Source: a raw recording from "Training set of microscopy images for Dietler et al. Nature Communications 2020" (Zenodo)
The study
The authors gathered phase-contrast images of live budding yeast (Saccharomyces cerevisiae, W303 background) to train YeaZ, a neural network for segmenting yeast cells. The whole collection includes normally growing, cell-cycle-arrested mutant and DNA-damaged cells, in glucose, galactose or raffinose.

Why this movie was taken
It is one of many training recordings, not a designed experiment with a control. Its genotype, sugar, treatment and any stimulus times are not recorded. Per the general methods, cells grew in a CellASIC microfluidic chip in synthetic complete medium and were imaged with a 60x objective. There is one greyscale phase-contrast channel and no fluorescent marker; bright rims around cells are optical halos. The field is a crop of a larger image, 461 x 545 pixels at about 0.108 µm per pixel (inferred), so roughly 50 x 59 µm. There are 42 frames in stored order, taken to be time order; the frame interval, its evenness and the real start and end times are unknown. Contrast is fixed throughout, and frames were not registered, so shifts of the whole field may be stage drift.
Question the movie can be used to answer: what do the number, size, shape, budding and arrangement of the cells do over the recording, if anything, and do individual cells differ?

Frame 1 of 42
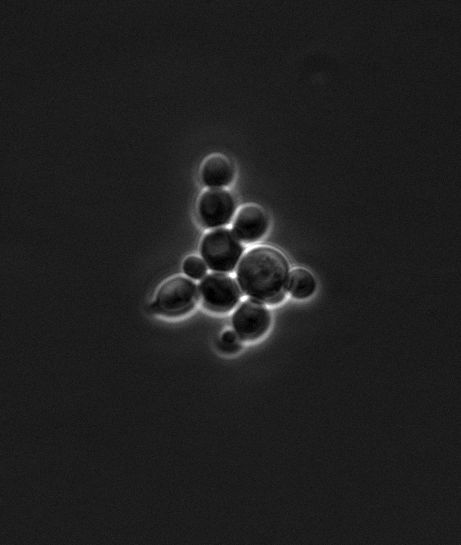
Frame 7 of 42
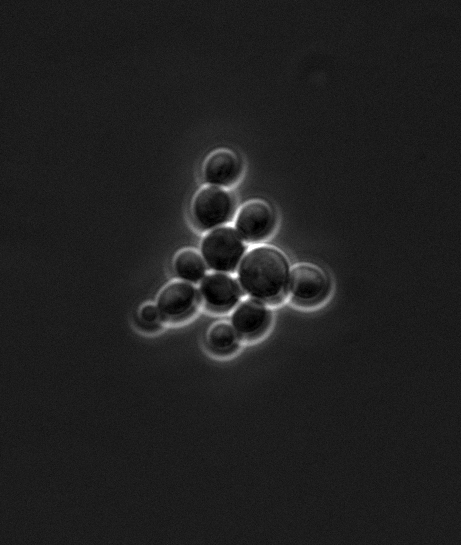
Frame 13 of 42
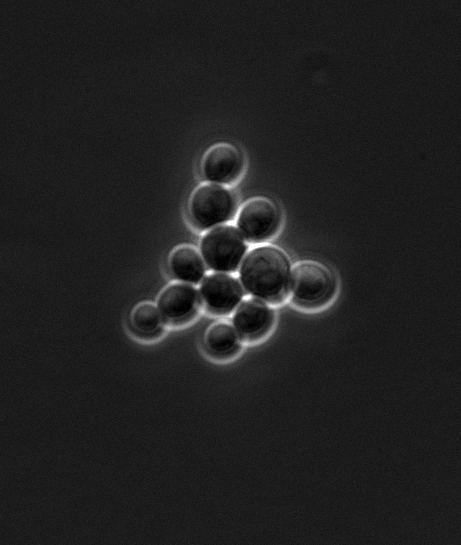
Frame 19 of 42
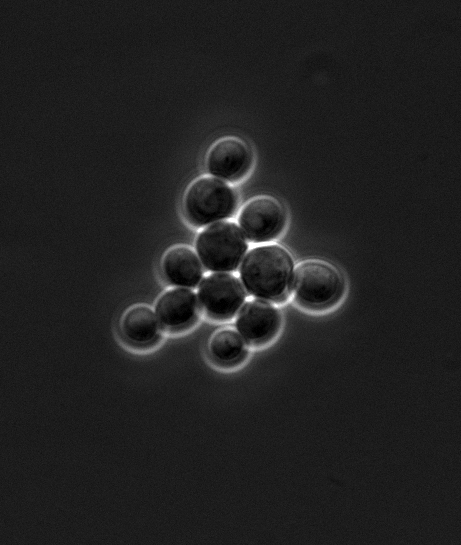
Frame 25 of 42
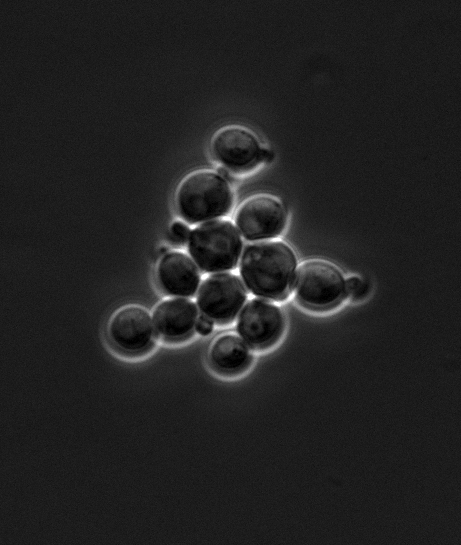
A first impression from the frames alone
Volume about doubles with no new bud, then cells of different sizes bud within a few frames. Seen: twelve bodies persist through frames 1-19 while buds and whole cells enlarge, and then about nine buds appear between frames 22 and 27. The budding cells differ in size, roughly 4.2 to 5.4 µm, so one common size threshold does not explain the timing. Inference: release from a shared delay before Start, such as adaptation after loading or a medium change, could produce this. Relatives that were in similar phases at frame 1 could also do so by chance.

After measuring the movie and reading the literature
Small yeast colony buds in bunched waves
In one small yeast colony no new bud appears for about twenty frames while total cell volume doubles, then nine buds appear within about six frames, soon after growth of the whole group speeds up.

The tests that would settle the cause cannot be run: there are no timestamps, medium log, neighbouring colony or Whi5 marker, and no second movie could be opened. What follows concerns one colony.

The bunched budding is real. Frame 1 shows twelve resolved bodies, the youngest a nub just emerging on the left cell, with a possible thirteenth hidden under the large cell. No further bud is seen until frame 22. By frame 28 there are 21 bodies, so nine buds came in about six frames; seven have an assigned mother. Summed volume is 1.98 times its start at frame 21, 2.01 by a second measure. Size at frame 21 does not separate budding from non-budding cells.

Does this need a delay before Start? Not by the growth clock. The wait is 21 frames before this wave and 13 between its start and the next. In growth the two match: 1.04 volume doublings, then about 0.95 to 1.0. Cells budding about once per mass doubling would do this without arrest. They merely grew slowly per frame at first: 27 frames per doubling until frame 17, 16 just after.

That speed-up is supported by outlines and, largely free of halo, by cell spacing, whichever cell is left out. At frames 17-18 all 12 bodies enlarge by more than 2% and all 16 touching pairs move apart. Against making this a trigger, frames 2-3 show a median jump at least as large, in fewer cells, with no buds following; interior brightness changes are mixed between cells. A changed frame interval would also give the bend. Sharpness drifts smoothly, so a focus jump is not seen. Projected area makes absolute volumes approximate, and the crop hides other colonies.

The grouping has two readings. If only four or five lineages are independent, random phases cluster this tightly in 17% or 7% of simulations. Yet bud-to-mother ratios at frame 1 ran from 0.23 to 0.74 among the later-budding pairs, which suggests convergence. One pair of about six, left and tip, clearly missed the wave and shows no new bud by frame 42; lower is uncertain because the ninth bud's mother is unclear.

I favour ordinary cycling with a shared speed-up (about 55%), over a released pre-Start delay (25%), an uneven interval (15%) and a budded-phase release (5%). Size and mother/daughter control of Start, imposed synchrony and release after blocked budding are known (PMC2756959, PMC8079375, PMC6303054). The source paper, as far as read, does not discuss this timing.

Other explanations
1. Shared delay before Start, released near f17-18 (medium change, adaptation, induced G1 cyclin), about 25%. For: growth speeds up in the whole group, shown by three measures, and buds follow 4-9 frames later in cells of unequal size. Against: cells grow and buds mature beforehand; one doubling explains the gap; an equal median jump at f2-3 is not followed by buds; at least the left/tip pair (1 of 6) does not join. Interior brightness, which seemed to reverse after f17, is mixed cell by cell: of 9 measured, 8 rose over f11-17, then 5 fell clearly, 2 stayed flat and 2 rose.
2. Uneven frame interval, about 15%. For: bulk growth, bud growth and wave spacing all run about 1.7-2 times faster per frame later; single-step jumps at f2-3 and f17-18 would fit time gaps. It could make the bend and shorten the burst in frames, but not the match in growth units. Not testable without timestamps.
3. Chance phase likeness among relatives (part of the best explanation). Simulated random phases fall within 0.35 cycle in 17% of draws for 4 lineages, 7% for 5, 3% for 6, 0.2% for 9. Not excluded.
4. Release from a budded-phase (G2/M) arrest, about 5%. For: mother and bud of some pairs bud almost together. Against: several mothers enlarge for about 10 frames first.
5. Artefact: rejected for the buds. No repeated frames, background steady. The sharpness measure rises smoothly (2.11 to 2.44 over f11-23), so a sudden focus jump is not seen, but slow focus drift may bias absolute sizes.

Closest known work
Nearest opened: PMC2756959 (passages). Same: Start depends on size and on mother/daughter identity, so cells of unequal size can bud at similar times. Differs: Whi5 reporter and known media. Left as new: only this one uncontrolled colony.
PMC8079375 (opened, passages): cln1-3-delta PMET3-CLN2 cells in a chip start the cycle when methionine is removed; cites Charvin et al. for pulse synchronisation and Rahi et al. for the strain. Same: wave-like budding. Differs: imposed stimulus, none recorded here.
PMC6303054 (opened, passages): cells blocked from budding keep growing and bud on release. Differs: optogenetic block.
PMC4016136 (opened, passages): model of colonies synchronised by CLN2 pulses.
PMC9678356 (opened, passages): growth changes of single cells in a chip after salt; cell-to-cell variation. Differs: known stress.
PMC6212832, PMC6510831 (not opened, openings only): lag after carbon-source shifts.

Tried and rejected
Threshold footprint of the colony: unstable between thresholds. First watershed failed on the tiny bud. After frame 28 one track merges top with its bud, another loses left and tip after reseeding; both give about 0.95-1.0 doublings for f22-35. Treating nine buds as independent uniform events (p about 5e-6) rejected because pairs are related. Time-gap test from cytoplasm texture inconclusive (correlation falls gradually from 0.92 to 0.79). Dark-interior area depends on brightness and exaggerates the growth change (0.019 to 0.117 doublings/frame), so its rates are not used. My first-draft claims that the f17-18 step was unmatched and that two pairs missed the wave were narrowed. Last part of a check crashed, redone in a check. Searches for loading lag and synchrony of relatives found no direct match.

